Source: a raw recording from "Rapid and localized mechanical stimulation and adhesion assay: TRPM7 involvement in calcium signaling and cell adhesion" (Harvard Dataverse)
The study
The authors vibrate the soft gel beside single human umbilical vein endothelial cells (HUVECs) with a glass probe and image intracellular calcium. One series varies the gel coating; the other compares siRNA against the ion channel TRPM7 with non-targeting siRNA.

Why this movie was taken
It is one of many single-field recordings, made to compare calcium signals between conditions. This one is from the TRPM7 siRNA group (electroporated 2 days earlier), on fibronectin-coated 20 kPa polyacrylamide at 37 C. Left: DIC. Right: YPet/ECFP ratio of the Cameleon FRET sensor, higher meaning more calcium; log colour scale: blue 1.5 or less, cyan 2.0, green 2.7, yellow 3.7, red 5 or more. Brightness follows sensor fluorescence; colour in dim areas is unreliable. 40x widefield, pixel size about 0.4 µm (inferred). 19 uneven frames, at 0, 30, 60, 90, 120, 213, 218, 223, 228, 237, 250, 280, 310, 340, 370, 400, 430, 460 and 490 s. The stimulus falls in the pause between frames 5 and 6: the probe is set about 6 µm from the cell edge, vibrated briefly (about 207 Hz) and lifted. The vibration is not filmed and the probe position is not logged. Fluorescence is smoothed and background-subtracted, with no bleach or drift correction.

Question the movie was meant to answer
Does the calcium ratio in this cell differ before and after the vibration, and if so, where and for how long?

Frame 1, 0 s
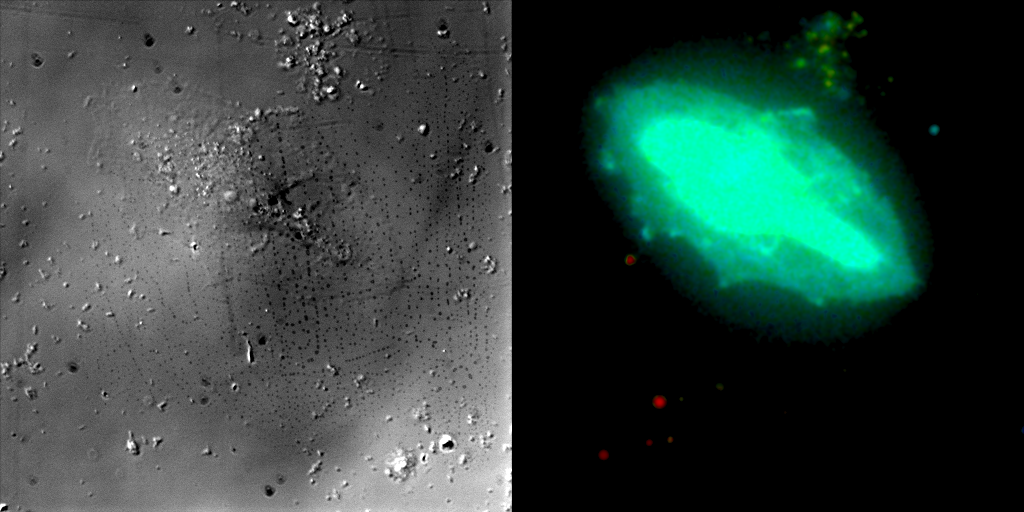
This is a single endothelial cell spread on a fibronectin-coated gel, to which its integrins link the contractile actin cytoskeleton. Endothelial cells normally hold cytosolic calcium near 100 nM, with pumps exporting it or loading it into the ER. Mechanical force can raise it through calcium-permeable channels in the plasma membrane, often amplified by IP3-receptor release from the ER; in HUVECs on vibrated gels, both steps are needed for a cell-wide response (PMC3203865). Cameleon reports this because calcium-bound calmodulin folds onto its partner peptide, increasing energy transfer from ECFP to YPet. The coming vibration will pull on the cell through the gel and its adhesions, testing whether calcium still responds when TRPM7, a proposed mechanosensitive channel, has been targeted by siRNA. How much TRPM7 remains cannot be seen here.

The cell appears to be at rest: the ratio is about 2.2 in both cell body and lamella, with no obvious local calcium hotspot, though one frame cannot exclude slow oscillations. The brighter elongated centre probably marks the thick cell body around the nucleus, with more sensor in the light path rather than more calcium, while the dimmer surround is thin lamella plus out-of-focus blur. Inward-curving stretches of the lower margin suggest an edge under tension between adhesions. Organelles make the cell granular in DIC.

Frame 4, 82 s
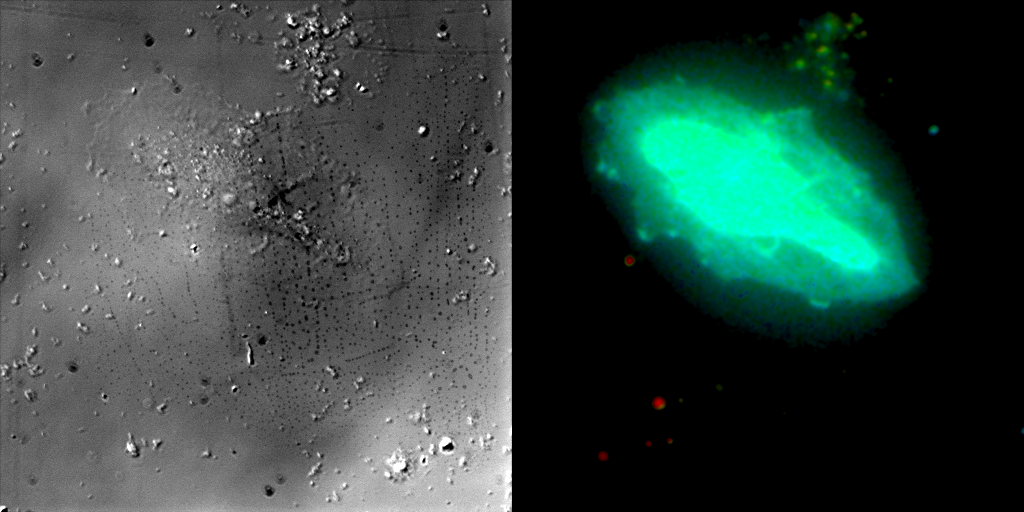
The cell holds its calcium steady while its edge keeps remodelling. Across four frames, by the recorded times 0 to 90 s, the Cameleon ratio stays near its starting value in both cell body and lamella, with no wave or lasting hotspot. At 30 s one side of the cell body reads slightly higher and the other slightly lower, then evens out; opposite shifts at opposite edges suggest brief misalignment of the two channels rather than a calcium gradient. Calcium entry and leak are therefore probably balanced by pumping, although spikes shorter than the 30 s sampling could be missed.

The margin is less static. On the lower side, the pointed corner between two inward-curving stretches blunts as its tip withdraws by about 3 µm, while the margin on one flank advances by about 1 µm and the arc on the other flank moves inward. Probably an adhesion at that tip has let go under cortical tension. On the opposite side a bright ridge, probably a ruffle or fold, becomes fainter. Local actin assembly and adhesion turnover would explain this, without any visible calcium change. This edge motion precedes the vibration, so similar motion later cannot by itself be called a response.

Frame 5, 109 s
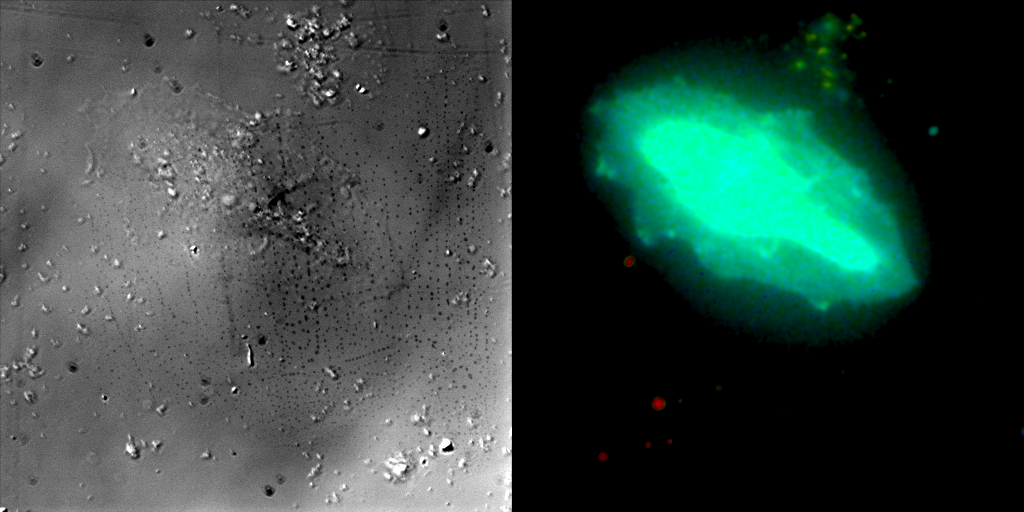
The cell reaches its last recorded moment before the vibration, 120 s by the recorded times, still holding calcium steady. The Cameleon ratio in cell body and lamella matches the previous frame within its pixel-to-pixel variation, with no hotspot at the margin. Entry and removal therefore still appear balanced, and five frames now give a flat baseline.

The edge continues to remodel. On the lower margin, a thin crescent, probably a small upfolded ruffle, gathers into a compact spot at the tip of a pointed corner, and the adjoining edge curves inward more clearly. Probably the ruffle is collapsing, and cortical tension is drawing in the membrane around a remaining attachment, though adhesions are unlabelled. A curved fold beside the cell body also becomes less distinct. These brighter patches share the neighbouring lamella's ratio, so they mark more sensor in folded or thicker cytoplasm rather than local calcium entry.

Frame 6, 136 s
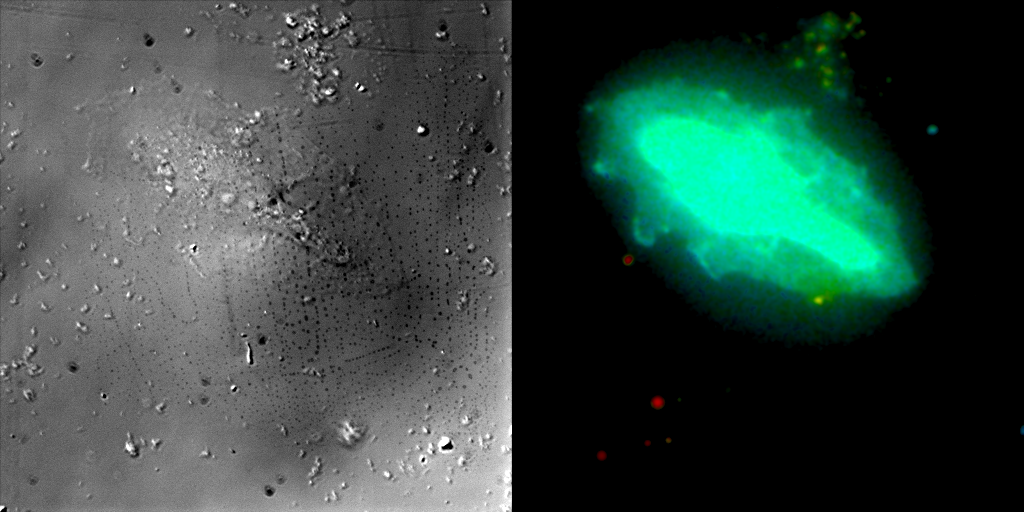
The cell now holds a local calcium rise at its lower margin, in the first frame after the vibration (213 s by the recorded times). Around the pointed corner, the Cameleon ratio climbs from about 2.2 to as much as 3.5 at the compact spot and about 2.5 in the adjoining lamella. The excess falls with distance, from about 13% at 7 µm to 5% at 12 µm, leaving a shallow rise of 2 to 4% in that end of the cell, while the rest stays at baseline. An elevated patch that fades inward, without an opposite dip elsewhere, argues against channel misalignment or a stray bright particle alone.

Loose debris on the gel just beyond this corner has shifted or vanished since 120 s, while debris elsewhere stayed put, so the probe probably touched down on this side. Strain there probably let calcium in through mechanosensitive channels, possibly residual TRPM7 or others; small membrane damage is an alternative. In other HUVECs, local responses like this predominate when store release is blocked (PMC3203865), so entry without ER amplification fits, although an earlier wave could have passed during the 93 s gap.

The margin around the responding corner has also withdrawn by about 2 µm. Farther along, a straight ridge and a curled ruffle have formed at baseline ratio, so folding alone does not produce the signal.

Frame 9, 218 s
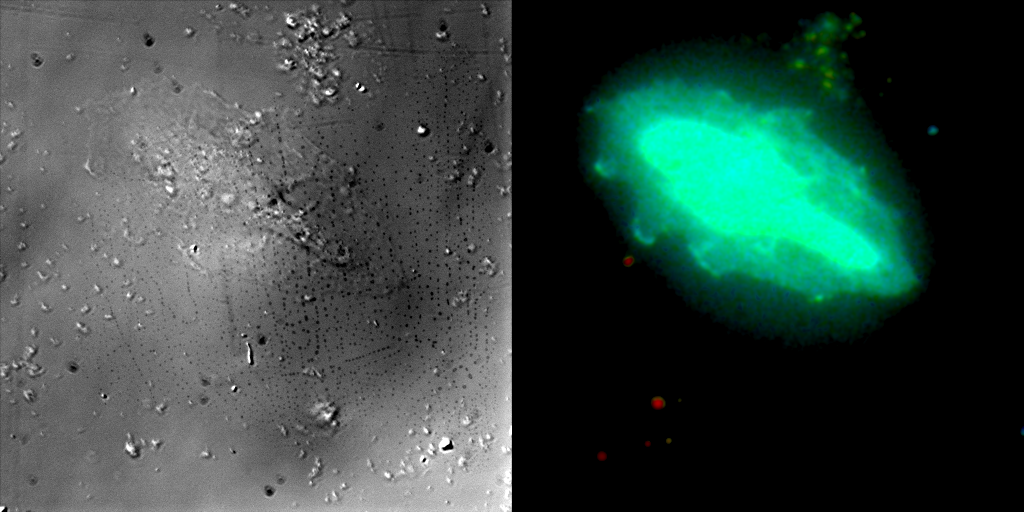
The cell clears its local calcium rise within seconds. At 218 s by the recorded times, 5 s after the elevated frame, the compact spot has fallen from about 3.5 to 2.5 and the adjoining lamella from 2.5 to under 2.3, against a baseline of 2.2. The shallow excess across that end of the cell ebbs more slowly, from about 4% at 213 s to 3% at 218 s and 2% at 223 s, as expected if calcium spreads by diffusion while it is removed. No wave travels into the cell body, so release did not visibly spread from store to store.

Probably the entry pathway had closed, or the membrane had resealed. The remaining calcium would then be diluted by diffusion into the larger cell volume, bound by buffers and pumped out or into the ER. Such quick recovery argues against a lasting membrane hole. The spot itself persists, so loss of sensor does not explain the fall. Its slight increase at 228 s accompanies opposite shifts along opposite margins, suggesting channel misalignment rather than renewed entry. The onset remains hidden in the stimulus gap, so total duration is unknown.

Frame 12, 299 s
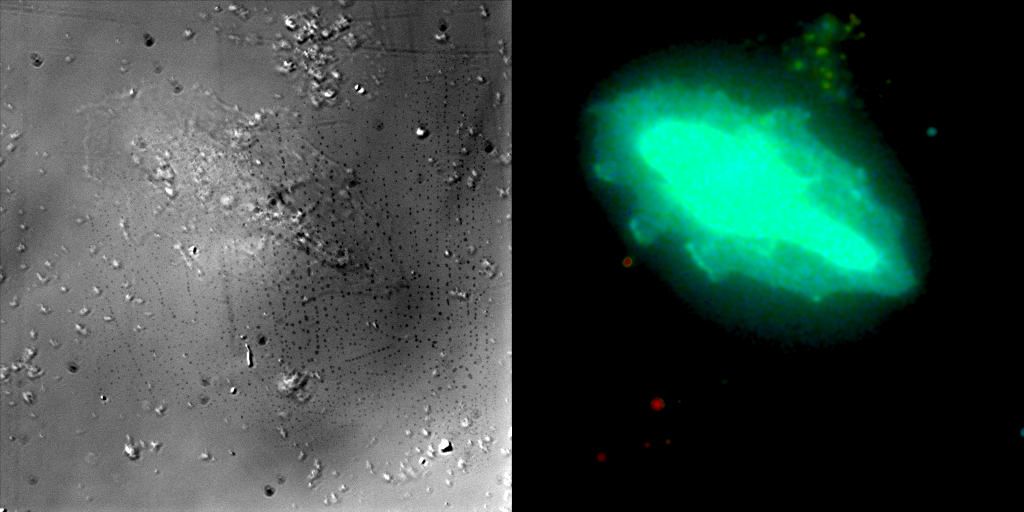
The cell returns fully to its resting calcium level while its edge goes on remodelling. From 228 to 280 s by the recorded times, the Cameleon ratio shows no second rise, spreading wave or sustained plateau, and by 237 s the lower corner and the end of the cell around it match baseline. At 250 s the lower flank of the cell body reads higher and the upper flank lower, then both even out, supporting the earlier reading of channel misalignment. Extrusion and buffering have apparently kept pace with any remaining entry. Delayed ER release or store-operated entry large enough to raise the ratio is therefore not evident, though smaller fluxes could be missed.

The margin on and beside that corner keeps withdrawing, by about another 1 µm, and its compact spot fades in brightness. The curled ruffle farther along the same margin loosens into a broader loop, while the straight ridge between them keeps its length. Probably actin turnover is unfolding some membrane, although slight focus change may contribute. The withdrawal is centred where calcium rose, so strain or calcium-triggered contraction may have started it; because the edge also remodelled before the vibration, this is only a possibility.

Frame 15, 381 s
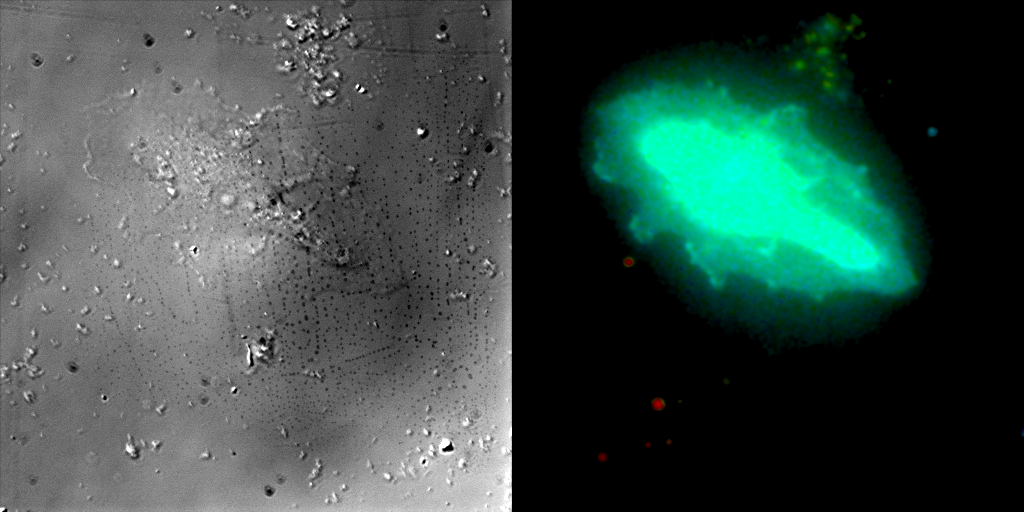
The cell keeps its calcium at the resting level while its actin-rich edge continues to reshape. From 280 to 370 s by the recorded times, the Cameleon ratio stays even through cell body and lamella, including the corner that rose after the vibration. The transient therefore left no visible oscillation or slow second phase. At 310 s, ruffles at the far end of the lower margin read slightly low, then recover; probably these thin folds moved between the two channel exposures.

Along the lower margin, the long ridge shortens into a pointed edge that extends by 2 to 3 µm, and a small new point grows out by about 1.5 µm between it and the lower corner, dividing the border into inward-curving arcs. One arc holds its position and the one beside the corner moves inward by less than 1 µm, so the scalloping arises mainly because points push out, probably by local actin assembly, while tension holds the membrane between them. The margin around the once-elevated corner keeps withdrawing, now more slowly. On the opposite margin, a fold opens into a clearer arch. The new points and the arch form at baseline calcium, so they need no detectable rise and look like continued spontaneous remodelling.

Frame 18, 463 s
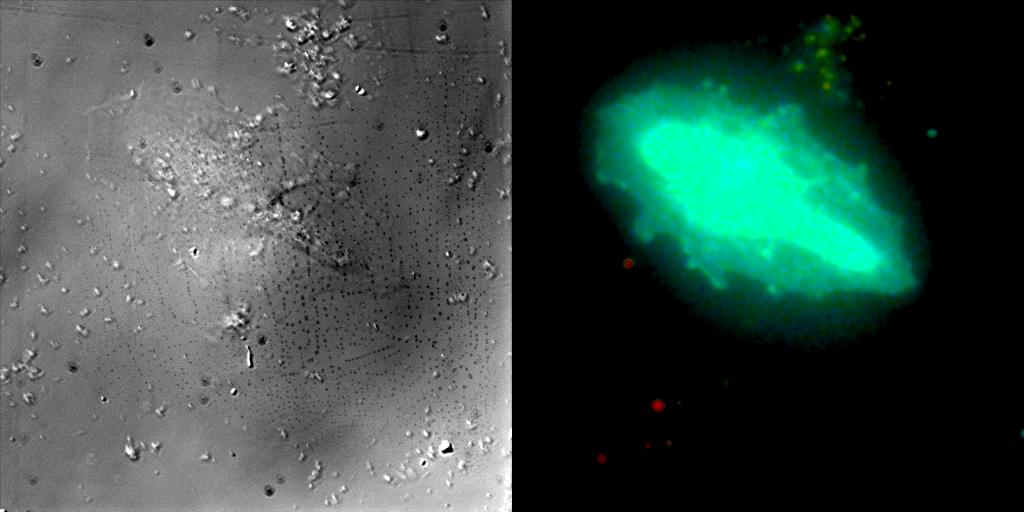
The cell still holds resting calcium about four minutes after its local rise, so no late wave or delayed second phase has appeared. From 370 to 460 s by the recorded times, the Cameleon ratio stays near baseline in cell body and lamella. At 430 s the upper margin reads slightly high and the lower margin low, then both even out, which again fits channel misalignment.

Tension and protrusion keep redistributing along the edge. The new point on the lower margin sharpens into a compact tip by 400 s and persists, while the neighbouring corner that carried the calcium rise blunts into a smoother border. Its tip withdraws by about 1 µm and its flanks retreat less, so adhesion there is probably loosening rather than lamella filling in, while the new tip stays anchored. Farther along, the curled ruffle spreads into a less distinct lobe, and in DIC the wavy far edge straightens, probably as folded membrane flattens. The once-responding corner has therefore lost its distinct shape without another detectable calcium rise.

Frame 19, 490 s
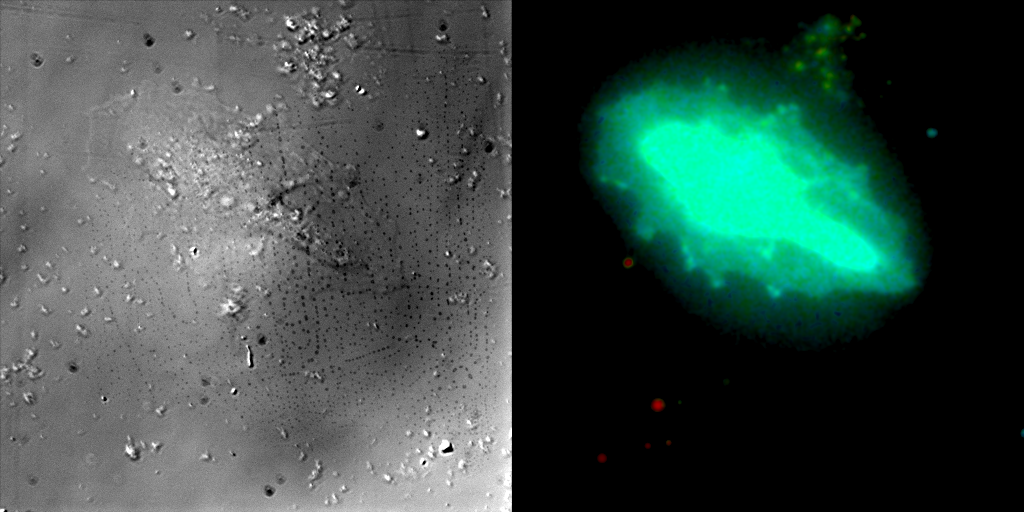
The cell ends the recording at resting calcium, 277 s after its local rise was caught. The Cameleon ratio is about 2.2 in cell body and lamella alike, within 1% of the first frames, and the site of the responding corner matches its surroundings.

The lower margin keeps remodelling. The recent tip broadens and advances by about 1 µm, and the ridge beside it gathers into compact points separated by inward-curving arcs. The arcs themselves hardly move, so protrusion at the points explains the shape better than fresh inward pulling, with cortical tension probably holding the membrane between attachments. In DIC, an unlabelled clump just beyond this margin shifts about 6 µm in 30 s while nearby particles stay put. It lay still until the vibration and has been travelling since, so it is most likely debris knocked loose and carried by fluid rather than something the cell is pulling.

So the cell shows one local rise after the vibration, largely gone 5 s after it was first seen. Its onset is unseen, and without a control cell it cannot show what TRPM7 contributes.

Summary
This endothelial cell holds on to the gel through adhesions linked to contractile actin, while pumps and buffers keep cytosolic calcium low against entry and leak. From 0 to 120 s (recorded times) the Cameleon ratio stayed flat, near 2.2, while ruffles and margin arcs remodelled. At 213 s, the first frame after the vibration, calcium was raised at one pointed lower corner: up to about 3.5 at a compact spot and 2.5 in adjoining lamella, fading to a few percent within about 15 µm. Strain through the gel probably opened calcium-permeable channels there, though small membrane damage is possible. In other HUVECs, vibration responses need outside calcium, and local ones predominate when store release is blocked (PMC3203865), so this looks like entry without ER amplification. By 218 s the rise was nearly gone, as diffusion, buffering and pumping would produce, and no wave into the cell body was seen. Calcium stayed at baseline from 237 to 490 s; brief opposite shifts along opposite margins fit channel misalignment. Meanwhile the margin around the responding corner withdrew, and new points pushed out farther along it.

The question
The movie answers partly. The ratio differs after the vibration, but only locally and briefly: the lower corner is about 30% above baseline at 213 s, 7% at 218 s and 1% at 223 s. A shallow rise of 2 to 4% in that end of the cell is gone by 237 s. The rest of the cell shows no lasting change through 490 s. Onset, peak and any earlier wave fall in the unfilmed 93 s gap. The probe position is unlogged, but loose debris was displaced mainly on the gel beyond this corner, which supports a link to the stimulus. One siRNA cell cannot show what TRPM7 contributes: of five other recordings examined, a same-day non-targeting cell also responded locally, though it recovered over tens of seconds, and another non-targeting cell responded throughout; two TRPM7-siRNA cells had larger local rises, and a third answered only its second vibration. In mesenchymal stem cells, TRPM7 siRNA reduces force-induced calcium entry (PMC4337650).

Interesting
1. The calcium rise was highest at a compact membrane spot already present at 120 s. Folded, anchored membrane may concentrate force or channels. Confidence is low to moderate, since this is one event. Test: image a membrane marker, paxillin and fast calcium while varying probe position.

2. The margin around the responding corner, which had moved only about 1 µm in the first 120 s, withdrew about 2 µm across the vibration and 4 to 5 µm in all by 490 s, mostly after calcium had recovered. Strain may have loosened its adhesions, or calcium may have triggered contraction; spontaneous retraction remains possible, since another corner withdrew about 3 µm before the vibration. The movement is clear, its cause is not. Test: compare unstimulated and control-siRNA cells, with paxillin imaging and with and without Rho-kinase inhibition.

3. An unlabelled clump lay still until 120 s, was displaced by 213 s, then travelled about 70 µm by 490 s, slowing from about 0.7 to 0.2 µm/s. Starting with the stimulus and slowing afterwards fits debris knocked loose by the probe and carried by fluid better than a motile cell. Motion is certain, identity is not. Test: continuous DIC with tracer beads and nuclear and membrane dyes.

